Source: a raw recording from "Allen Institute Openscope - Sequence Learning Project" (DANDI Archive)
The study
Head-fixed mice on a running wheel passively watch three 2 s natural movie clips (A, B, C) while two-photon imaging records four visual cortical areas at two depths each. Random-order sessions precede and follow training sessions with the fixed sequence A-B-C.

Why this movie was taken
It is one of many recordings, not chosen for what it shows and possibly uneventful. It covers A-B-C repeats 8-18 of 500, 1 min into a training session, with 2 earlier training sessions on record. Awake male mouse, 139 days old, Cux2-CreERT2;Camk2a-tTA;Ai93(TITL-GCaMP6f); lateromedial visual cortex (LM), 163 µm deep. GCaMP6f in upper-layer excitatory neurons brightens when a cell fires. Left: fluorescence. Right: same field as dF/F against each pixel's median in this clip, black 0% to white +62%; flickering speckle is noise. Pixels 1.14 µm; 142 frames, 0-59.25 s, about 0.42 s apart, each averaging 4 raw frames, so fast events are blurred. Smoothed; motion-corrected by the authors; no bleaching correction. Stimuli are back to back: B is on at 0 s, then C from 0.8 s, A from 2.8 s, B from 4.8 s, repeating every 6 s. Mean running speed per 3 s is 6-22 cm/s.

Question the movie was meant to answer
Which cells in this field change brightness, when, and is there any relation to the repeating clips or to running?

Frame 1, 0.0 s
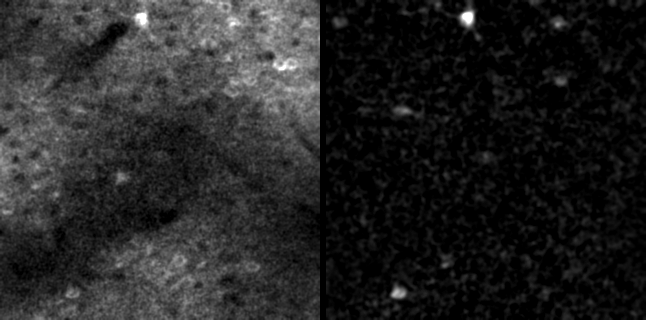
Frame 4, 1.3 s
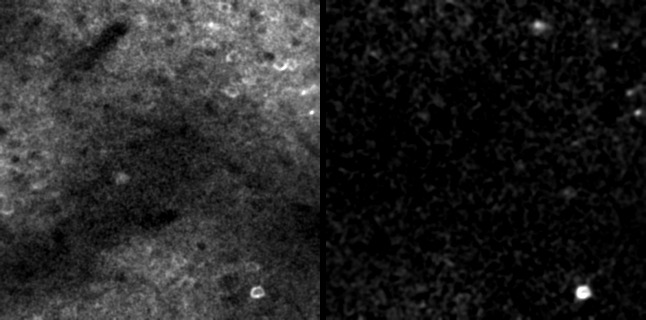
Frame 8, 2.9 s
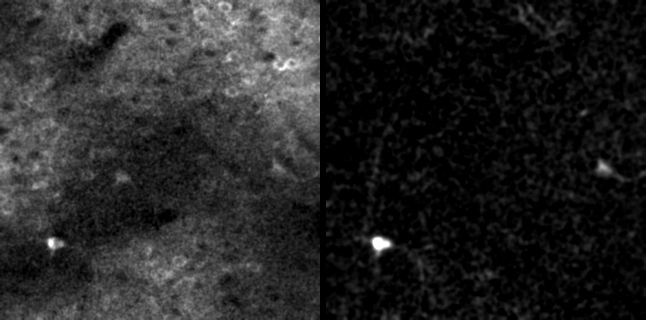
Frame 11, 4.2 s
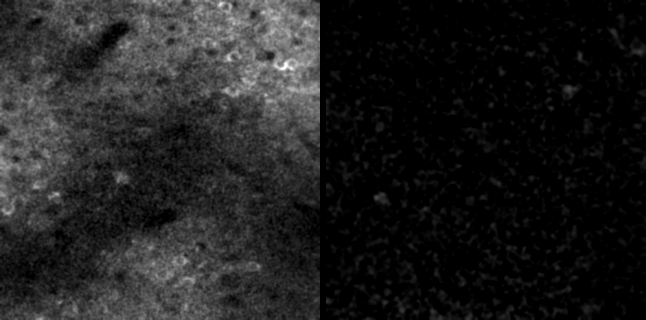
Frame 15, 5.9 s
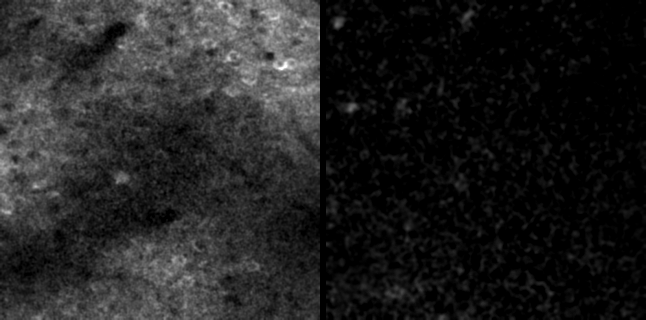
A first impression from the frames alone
Neuropil glow seems to follow the clip cycle, and it may rise in a B where the vessel-side cell fails. Seen: the dF/F background is denser and greyer in frames late in B (0.0, 18.1, 30.3, 42.0, 48.3 s) and around A's onset (2.9, 15.1, 45.4, 57.1 s). It is darker in late A to early B and in mid C (4.2, 5.0, 31.9, 35.3, 47.1, 55.5 s). At 36.1 s, when the vessel-side neuron and its companions barely fire, the background still looks denser than at 35.3 or 37.0 s. Known: upper-layer neuropil calcium pools many axons and dendrites, so it approximates local population and input activity. Inference: the input volley late in B may have arrived at 36.1 s while the cells stayed below threshold. That would place the failure in local excitability or inhibition rather than in missing visual drive. The notes treat the speckle only as noise. A display floor at zero would make a small rise in the mean look like more speckle, so the effect needs numbers.

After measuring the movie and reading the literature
Background glow between nerve cells follows film clips
The diffuse glow between nerve cells in this patch of mouse visual cortex rises by about 1-2% at fixed moments of the repeating film, an ordinary visual response; one repeat in which a particular cell responded weakly while the glow rose normally is within the usual scatter.

The decisive test for the reader's idea came out against it. At 36.1 s the haze rose normally, but only 2 of 4 measured late-B cells were weak; the other two fired as usual. Given those four cells, the haze at that moment is unremarkable (residual z 0.95). This is one event in ten B clips. Amplitudes of haze and vessel-side cell are not significantly related (rho 0.31, p=0.38), nor is the haze steadier than the cells (CV 0.52 against 0.16-0.80). At 12.2 s, the cell's nearest true failure (5%), the haze was small; at 54.2 s the cell fired at 52% with almost no haze rise.

The rhythm of the haze is real. Clip phase explains 48% of soma-free fluorescence against 9% shuffled, in 5 of 5 subregions. The rise around A onset appears in 9 of 9 cycles and the late-B rise in 8 of 9. Interleaved halves of tissue agree at 0.99. Late B does not fade with distance from active cells; the A pulse partly does.

Could processing have made it? The dF/F display floor turns a small rise into speckle, but I used the other panel. Four-frame averaging blurs timing by about 0.4 s and cannot create 6 s locking; it can merge brief cell events. The excerpt holds ten of 500 cycles, and frame 87 was picked by eye. The vessel lumen modulates too, slightly more than equally dim tissue, so a small light leak or offset is not excluded and the strict test cannot be run on floored pixels. A leak as main cause is unlikely: pulses vary threefold across identical repeats, gain doubles from dim to bright tissue, and locked and unlocked parts share one gain curve. Motion shifts are unrelated, though image structure correlates -0.22 with the haze.

Some clip locking occurs in 5 of 5 other movies, and clips exceed grey in 2 of 2. The late-B rise itself is not general: significant in the same mouse's LM training movie (8 of 9), 9 of 10 in its random-order movie (p=0.065), not significant in another mouse's LM or in PM (6 of 9 each), and reversed in AM (1 of 9). Random-order LM looks alike before training, so learning is not needed.

Seen: a clip-locked glow. Inferred: pooled neurite and out-of-focus calcium. Untested: input, inhibition, excitability. Driven neuropil and both explanations for unreliable cells are published (PMC5519560); variable gain with stable timing for movies is also known (PMC8397750). What remains is a routine extension to these clips and fields.

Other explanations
1. Screen-light leak or detector offset as main cause, about 6%. For: vessel lumen shows the modulation (first vessel mask p<0.001, second p=0.038), and unclipped lumen gain is slightly HIGHER than equally dim tissue in 3 of 3 brightness bins (0.89/0.79, 0.91/0.86, 0.98/0.91); grey screen is lower. This formally meets the reader's refutation criterion, so a small additive part stays possible. Against as main cause: A pulses range from 0.8 to 2.9% on identical repeats, gain doubles from dim to bright tissue (0.73 to 1.51), and locked and unlocked gain curves coincide. Lumen pickup of surrounding glow is expected (about 0.6 in PMC5519560). A strict lumen null cannot be run, as the display floor clips dark pixels.
2. Motion or focus, about 4%. Shift SD 0.14 px, r with neuropil 0.01-0.02. Against my reading: image structure correlates -0.22 with neuropil over frames, though it is flat over clip phase (0.848-0.853).
3. Halo from in-plane somata: part of the A pulse (it falls with distance), not late B. Out-of-plane somata cannot be tested in one plane.
4. Running or arousal, about 4% for locking: r=0.36, p=0.11 with 3 s means only; locking is also present in a mouse with zero running (rec_16015530). Pupil not available. May explain amplitude scatter.
5. 36.1 s picked by eye from noise, about 15% for the bump itself.

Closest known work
Nearest: PMC5519560 (opened), Front Neural Circuits 2017. Layer 2/3 neuropil in mouse V1 is visually driven and Fano factors are 5-20 times smaller than in adjacent cells; it already offers that random cell firing may come from the cell's own processes or from a variable subset of inputs. Same: driven neuropil and the proposed reading. Differs: gratings, V1, OGB/GCaMP6s. My data do not reproduce greater neuropil reliability (late-B CV 0.52, against 0.16-0.80 in 4 cells).
PMC8397750 (opened), Nat Commun 2021: V1 natural-movie responses have stable timing and variable gain. Same: weak but timed response at 36.1 s. Differs: somata only.
PMC10849505 (opened): layer 2/3 V1 sequence learning; neuropil only subtracted in passages returned.
PMC10192216 (not opened): OpenScope soma and dendrite dataset.
Left as new: only that the neuropil response occurs for these clips in these LM, PM and AM fields, a routine extension.

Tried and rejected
- Strict lumen null: 20% and 58% of lumen pixels in the first masks are clipped at the floor; replaced by unclipped lumen and gain curves.
- Bright blob as static gain control: gain 1.22, not decisive.
- 'Whole ensemble failed at 36.1 s': rejected, 2 of 4 cells ordinary in a window wide enough for the earlier cells.
- 'Neuropil more reliable than cells here': rejected, CVs overlap.
- 'Late-B rise is general': rejected, AM reversed.
- A pulse as learned anticipation: similar in random-order LM; successor counts of 1-5 too few.
- Two script errors, rerun in a check.

